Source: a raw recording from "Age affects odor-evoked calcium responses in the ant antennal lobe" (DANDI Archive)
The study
The authors image odour-evoked calcium signals in the antennal lobe of living clonal raider ants (Ooceraea biroi), asking whether odour coding differs between young, nurse-like workers (about two weeks old) and older, forager-like workers (about two months old). Ants received five general odorants or two alarm pheromones at 3% or 48% (v/v in paraffin oil), or the solvent.

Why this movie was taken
It is one of many recordings in that comparison, not chosen for its content. A 15-day-old worker (ie1-DsRed, ObirOrco-QF2, 15xQUAS-GCaMP6s) is given 3% ethanol, a general odorant, triggered from 2.4 to 7.4 s. GCaMP6s reports calcium in Orco-positive olfactory sensory axons in the glomeruli. Two-photon, right lobe; up lateral, right anterior (picture may be rotated or mirrored). Top: mean of 4 planes, 25-70 µm deep; bottom: 4 planes, 85-130 µm, with separate contrast. Left: fluorescence; right: dF/F against the first 3 volumes (dark grey no change, brighter a rise, black a fall). 40 volumes, 1.21 s apart, 0-47.18 s; 0.385 µm per pixel. Only 8 of 33 planes are used, so other glomeruli are missed. Planes are aligned in x and y only: depth shifts can cause flicker or lobe-wide mottling, and bleaching slow dimming.

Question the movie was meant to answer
Does calcium in the imaged glomeruli change around the ethanol stimulus, and if so where, when and in which direction?

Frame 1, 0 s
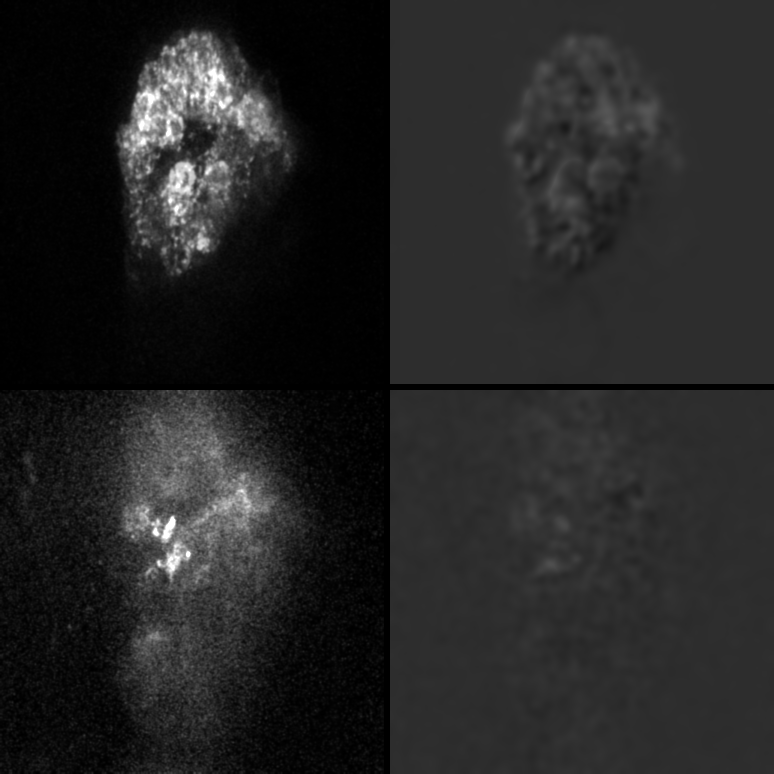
This is the antennal lobe, the first olfactory relay in the ant brain, still unstimulated. Sensory neurons in the antenna express an odorant receptor together with the co-receptor Orco, and their axons end in glomeruli, about 500 per lobe in this species. In insects generally, axons sharing a receptor converge on one glomerulus, where they synapse onto projection neurons and local interneurons. Odour-driven spikes open voltage-gated calcium channels in the terminals, so GCaMP6s here reports the sensory input, not the projection neurons' output. The experiment asks whether dilute ethanol raises calcium in particular glomeruli, or lowers it, for instance through reduced firing or presynaptic inhibition.

In the shallow planes, Orco-positive axons pack a lateral cluster of glomeruli around a dark, axon-poor core, and two rounded glomeruli stand out medial to it. Their resting brightness reflects axon density and reporter expression as well as calcium, so it does not rank activity. Deeper, signal is weak except for a few intense spots and an oblique strand reaching anteriorly, probably an axon bundle.

No glomerulus is clearly active. This volume belongs to its own baseline, yet the shallow axons already read about 5% above it overall and about 13% above it in the far anterior tissue. A rise spread over so many receptor types, with no odour present, is more likely the tissue's depth or freshly exposed, unbleached reporter than firing.

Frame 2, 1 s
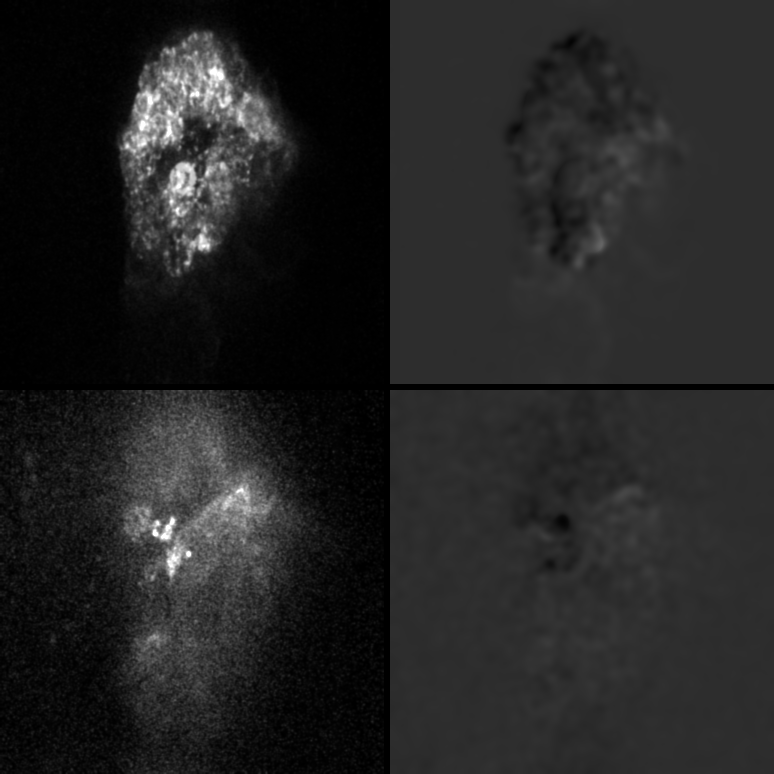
The antennal lobe is still unstimulated, and what changed is most likely its position rather than its sensory input. In a living ant, haemolymph pumping and muscle contractions probably nudge the brain in depth, bringing slightly different axons into each plane. Deep in the lobe, the intense spots break up and dim while the oblique strand sharpens into a continuous line, as expected if the plane now cuts along more of this probable axon bundle.

In the shallow planes, apparent losses along the lateral and posterior margins accompany gains toward the anterior side and at a small bright patch near the medial end. These follow edges and cut across glomeruli, whereas receptor-specific input should fill a whole glomerulus. Spontaneous firing could contribute locally, but one volume cannot separate it from movement. This volume also belongs to the baseline, so similar edge-like changes after ethanol should not be taken as responses.

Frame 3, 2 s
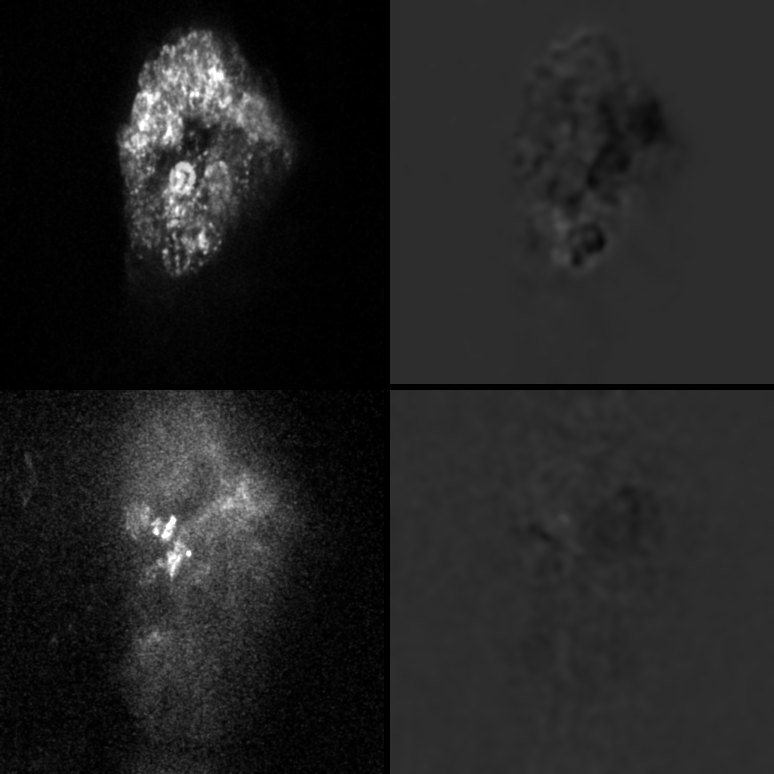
The antennal lobe still shows no odour response, and its axons seem to keep drifting through the imaging planes rather than responding. The far anterior tissue has fallen steadily over the three volumes, from about 13% above baseline to about 12% below it, while the small patch at the medial end, which gained signal a second ago, now falls about 12% below. The axon texture resembles the previous volume more than the first one, so this is further displacement and not a return to the starting depth. Deeper, the oblique axon strand loses its sharp line while the intense spots regain strength. Changes in both depth ranges at once, with the medial loss bordered by a slight gain on its posterior side, fit axons sliding through the planes better than receptor-specific input. A brief spontaneous burst in the medial patch during the previous volume remains possible.

The sign change is partly built in, because these three volumes define the baseline and their deviations must roughly cancel. The odour trigger comes at about this moment, but ethanol must still reach the antenna and drive the sensory neurons. The anterior darkening is therefore poor evidence for inhibition.

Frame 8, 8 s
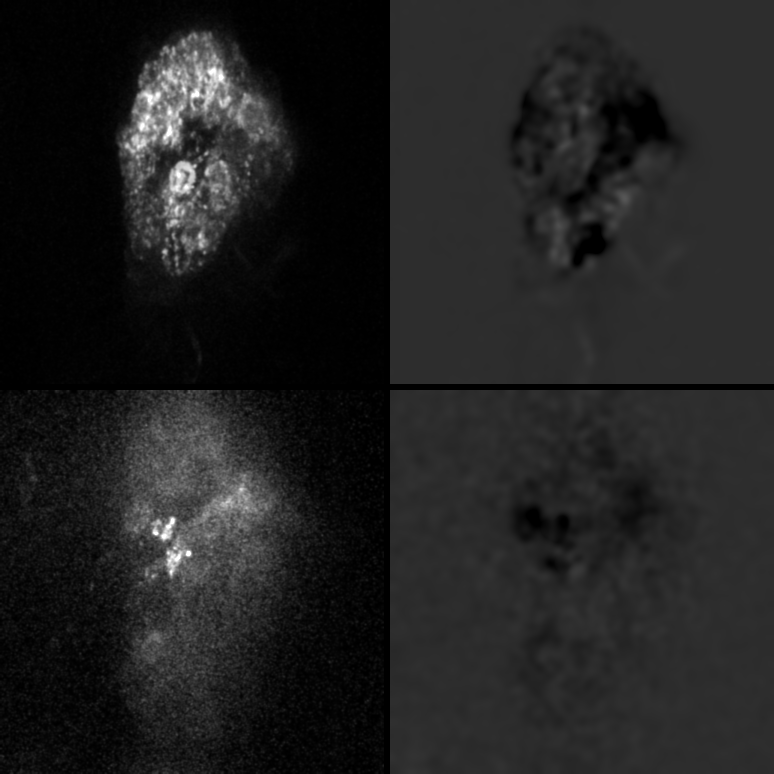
The antennal lobe passes through the ethanol stimulus without any imaged glomerulus showing a sustained calcium rise. Strong input should fill a whole receptor-specific glomerulus and, with GCaMP6s, build or persist over several volumes. The closest thing to a response comes at 6 s, about 3.6 s into the trigger, when the anteromedial margin brightens by about 25%. This is a candidate for ethanol-evoked input by its timing, but the gain spreads beyond the glomeruli to the lobe's rim, and one volume later the same tissue lies about 16% below baseline. Calcium decay could return it to baseline but not push it under, so displaced axons explain it better. A thin process medial to the lobe, perhaps a fine neurite or trachea, appears at 4, 6 and 8 s but not at 5 or 7 s, which also points to repeated depth shifts. The medial patch stays below baseline, by anything from 2 to 24%. The far anterior loss nearly clears at 5-6 s before returning, so steady presynaptic inhibition is unlikely there.

Deep in the lobe, the rounded patch posterior to the intense spots dims from 6 to 8 s. Reduced firing or presynaptic inhibition could cause this, but the spots beside it and the anterior strand also lose signal by 8 s, so axons leaving the plane are more likely. A weak response hidden beneath the movement, or in unimaged glomeruli, remains possible.

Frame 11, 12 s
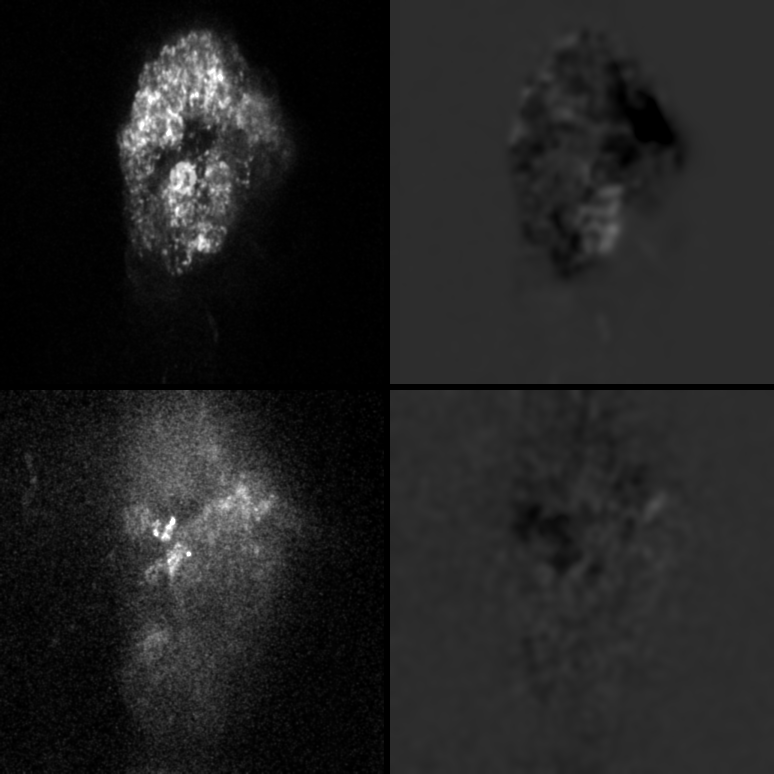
The antennal lobe is now about 5 s past the ethanol trigger's end, and its glomeruli show neither a clear lasting response nor a decaying one. The most response-like change comes at 12 s, when the anteromedial glomerular tissue brightens down to the medial patch. A delayed or rebound burst in those axons is possible, but the gain is crossed by fine bands, as expected if the brain moved while the plane was being scanned, and it arrives with a thin process reappearing medial to the lobe.

The anterior loss nearly clears at 10 s, then returns strongly at 11-12 s. Presynaptic inhibition would have to lift and return within about a second, so tissue motion explains it better.

Deeper, the anterior strand gains a bright extension at 12 s while the rounded patch posterior to the intense spots partly recovers, which supports axons re-entering the plane. The spots themselves stay below baseline, probably through a lasting depth offset or bleaching, though reduced calcium cannot be excluded.

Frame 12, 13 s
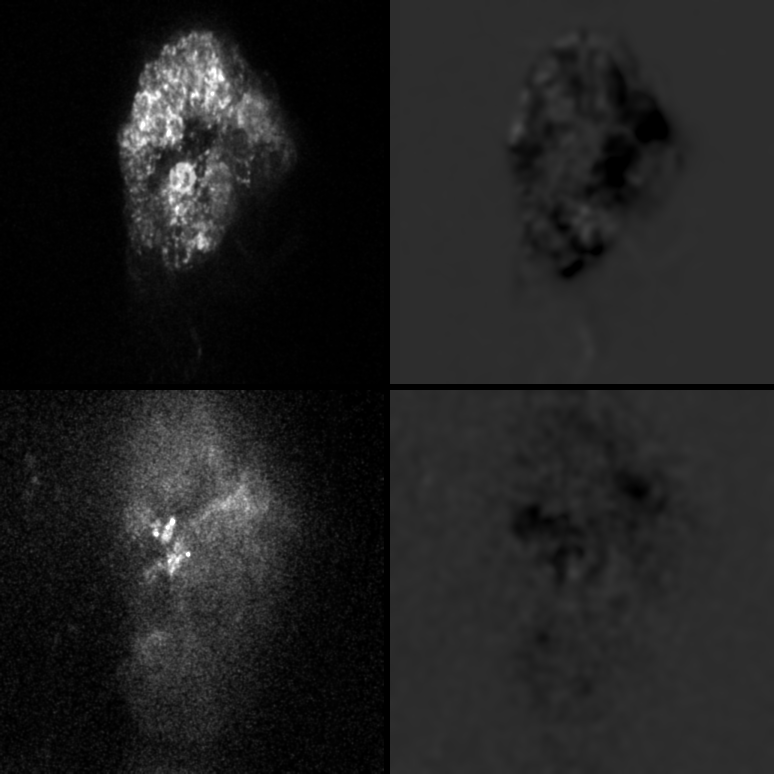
The burst-like brightening in the anteromedial glomeruli has collapsed within one volume, which argues against the delayed or rebound response considered at 12 s. The tissue swings from about 20% above baseline to about 15% below it, and calcium clearance with GCaMP6s unbinding would leave a fading tail rather than undershoot. Only a faint gain remains in the middle, while the loss at the medial tip deepens.

The more anterior of the two rounded glomeruli loses much of its granular axon texture, and the loss between it and the anterior margin, already present at 11-12 s, deepens. Presynaptic inhibition could lower terminal calcium, but it should not blur the axons' fine structure; a depth shift would. The thin medial process also lies further posteriorly and curves more, and deep in the lobe the anterior strand's bright extension turns into a loss. Movement therefore probably dominates again.

The deep spots remain below baseline, so a lasting offset, bleaching or reduced calcium there is still unresolved.

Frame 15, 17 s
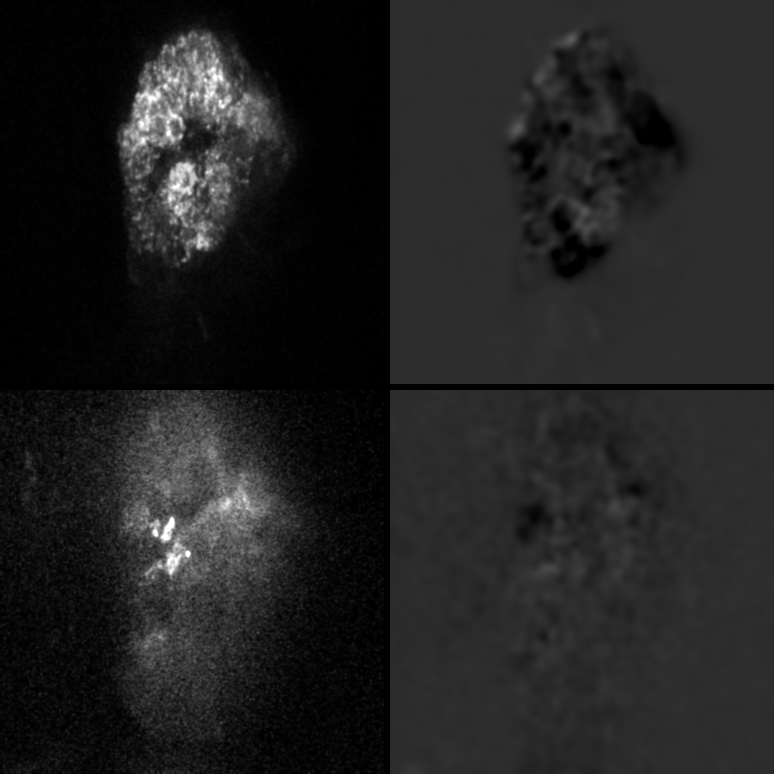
The antennal lobe is sliding further from its starting depth rather than producing a late ethanol response, about 10 s after the trigger ended. At 15 s the shallow axons still show nearly their earlier pattern, but by 17 s they match the baseline less well than at any time so far. The posterior rounded glomerulus changes from a ring to a more filled profile, as expected if the plane cuts it at a new level. Its anterior neighbour regains granular axon texture, and the loss lateral to it, still strong at 15 s, largely clears by 17 s. Release from presynaptic inhibition could restore calcium, but would not by itself redraw this structure.

Deep in the lobe, the more medial intense spots recover, with a slight gain along their medial side by 16 s. That makes bleaching an unlikely main cause of their earlier dimming. A deficit persists at the posterior edge of the spots.

The far anterior loss also persists, and the loss at the medial tip has widened. Such edge losses fit lasting displacement or tilt, though reduced calcium there cannot be excluded.

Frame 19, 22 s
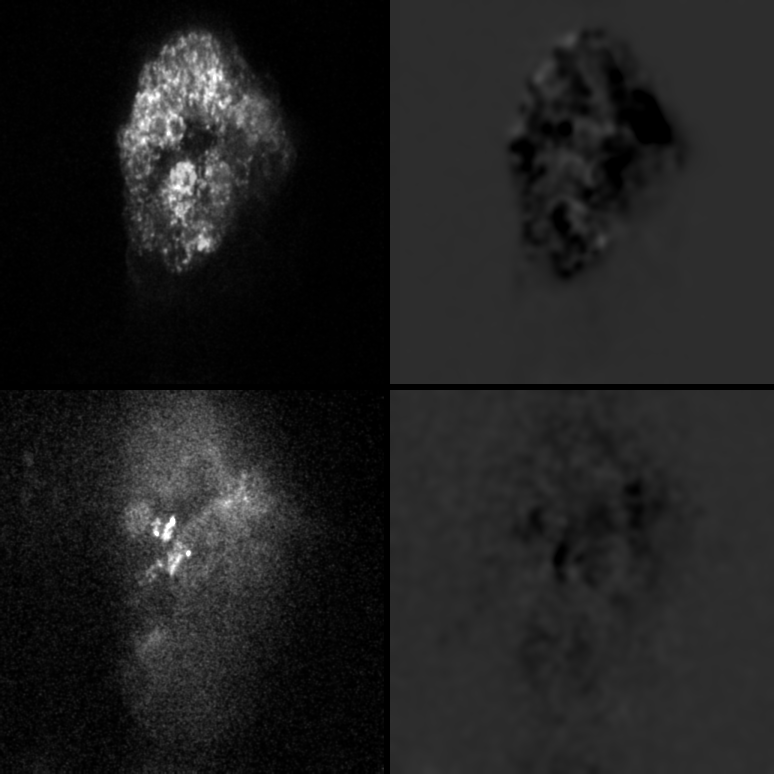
The antennal lobe still shows no ethanol-locked response, and its sensory axons probably keep moving through the imaging planes. The anteromedial glomerular tissue repeats its earlier burst-like pattern, brightening most at 21 s and falling to or below baseline by 22 s. Spontaneous firing is possible, but such an abrupt loss again lacks the usual GCaMP6s tail. The posterior rounded glomerulus also reverts to a ring at 18-19 s and fills again by 21 s, a structural change that calcium alone would not readily explain.

Two losses suspected of being lasting prove partly reversible: the medial-tip deficit shrinks from about 50% to about 25% by 22 s, and the rounded patch posterior to the deep spots brightens without reaching baseline. The medial deep spots dim again, so their recovery at 17 s was temporary. A loss around the more anterior rounded glomerulus, present from 18 s, eases at 21 s and returns. Presynaptic inhibition there cannot be excluded, but its late, patchy onset does not point to ethanol.

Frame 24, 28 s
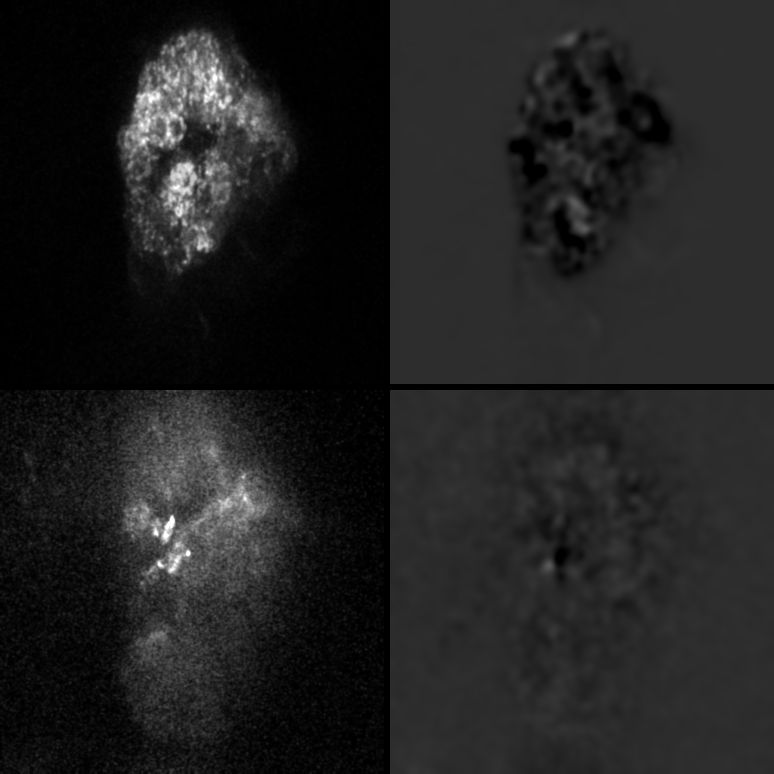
The sensory axons in the anteromedial glomeruli brighten again, weakly at 23-24 s and clearly, by about 15-20%, at 25-27 s, but probably because the lobe is displaced. The gain has gone from that flank by 28 s, when the tissue lies about 19% below baseline. Two strong volumes in a row make spontaneous firing more plausible than in the one-volume flashes. However, the medial tip falls to about half its baseline signal at 23 s and partly recovers at 28 s, in step with the gain, and the brightening ends without the usual GCaMP6s tail. Opposite changes on neighbouring flanks fit a tilt or shift. Beginning over 15 s after the trigger ended, it is a poor candidate for an ethanol response.

At 28 s a further shift affects both depths: the thin medial process reappears, the deep axon strand sharpens into a continuous line, and the loss beside the deep spots contracts to a small loss-gain pair. This is not a return to the starting position, because the posterior rounded glomerulus keeps its filled, granular profile and the shallow axon pattern resembles the baseline no better than before. The far anterior loss also opens at its centre, leaving a ring, so uniform inhibition there looks less likely.

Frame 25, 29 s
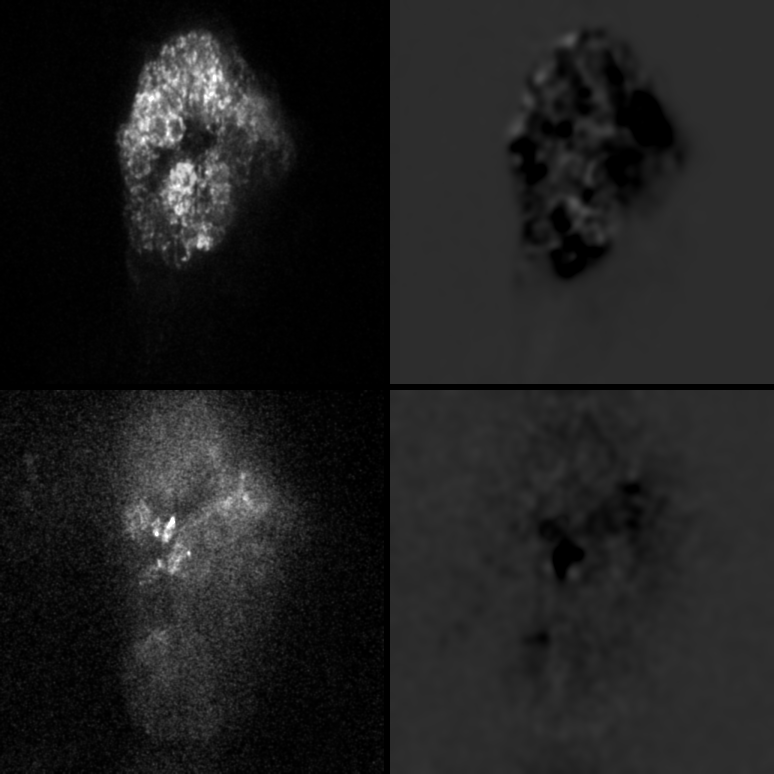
The partial recovery at 28 s lasted only about one volume, and the sensory axons again leave the imaging planes in several places at once. At 29 s the losses grow at both depths: the ring of loss in the far anterior tissue fills in, the loss between it and the axon-poor core deepens, and the medial-tip deficit returns to about half the baseline signal as that edge of the lobe thins. The thin medial process fades too. Deep in the lobe, the deficit at the medial intense spots enlarges, the oblique strand weakens toward its anterior end, and the loss in the faint medial patch comes back.

Widespread presynaptic inhibition could lower calcium in many terminals together, but it would not easily make the strand and the process fade in step, and the two rounded glomeruli mostly keep their texture. About 22 s after the trigger ended, a drop this abrupt and patchy is unlikely to be an ethanol response.

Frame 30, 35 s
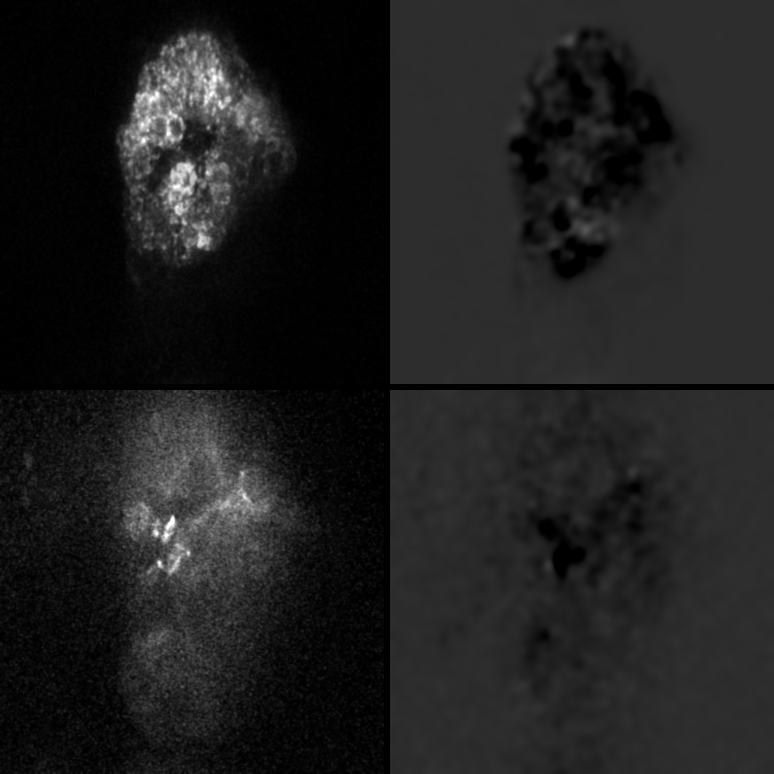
The antennal lobe still shows no ethanol-linked calcium change nearly 28 s after the trigger ended. Its axons have settled into an offset position, with a nearly constant shallow texture and smaller movements on top. Shallow signal over the whole lobe is now about 16% below baseline after a gradual decline, as bleaching would give, although displacement contributes. The deficits at the medial tip and the medial deep spots persist through all these volumes. These patches are too deep and sharply bounded for bleaching alone, and late reduced calcium cannot be excluded.

The two depths also change together. At 31 and 35 s the far anterior loss shrinks and fine axon texture returns along that margin, while the more lateral deep spots lose signal at their posterior edge. At 33 s the anterior loss is fuller and the deep strand's anterior end darkens, then its fork sharpens again by 35 s. One shift of the tissue explains these opposite changes more simply than separate inhibition and release in different axons. The faint anteromedial gain at 30 and 35 s is no larger than earlier flicker, so it is not evidence of firing.

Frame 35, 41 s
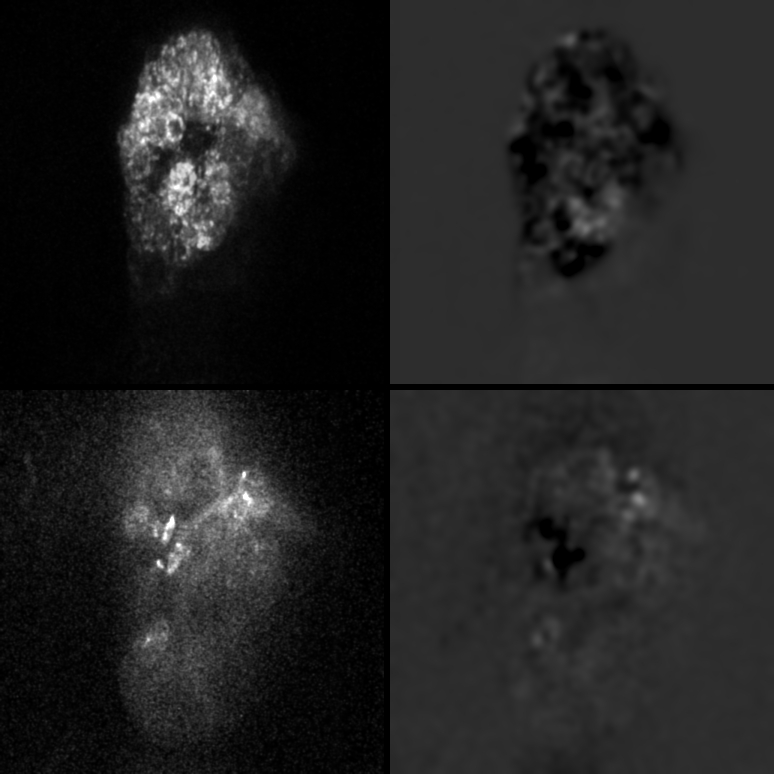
The deep axons brighten together for the first time at 41 s, while the shallow lobe keeps its offset position. Through 36-40 s the anterior end of the oblique strand mostly lies below baseline. Within one volume its fork points, already faintly visible, brighten by about a third, the faint medial patch changes from a loss to a small structured gain, and the dim tissue around both rises as well. The deep tissue lateral to the strand and the lateral intense spots do not change. In the shallow planes the anteromedial tissue brightens and the far anterior loss, full at 40 s, shrinks, but the two rounded glomeruli and the lateral cluster look as they did before.

A small tilt could bring brighter tissue into the anterior and medial deep planes, and the newly structured medial patch favours that. A spontaneous burst shared by many axons could raise calcium this fast too, and one volume cannot decide; in late pupae of this species, sensory neurons do show synchronous calcium events (PMC13733831), but that is a different stage. The deficits at the medial deep spots and the medial tip persist. Nearly 34 s after the trigger ended, it is a poor candidate for an ethanol response.

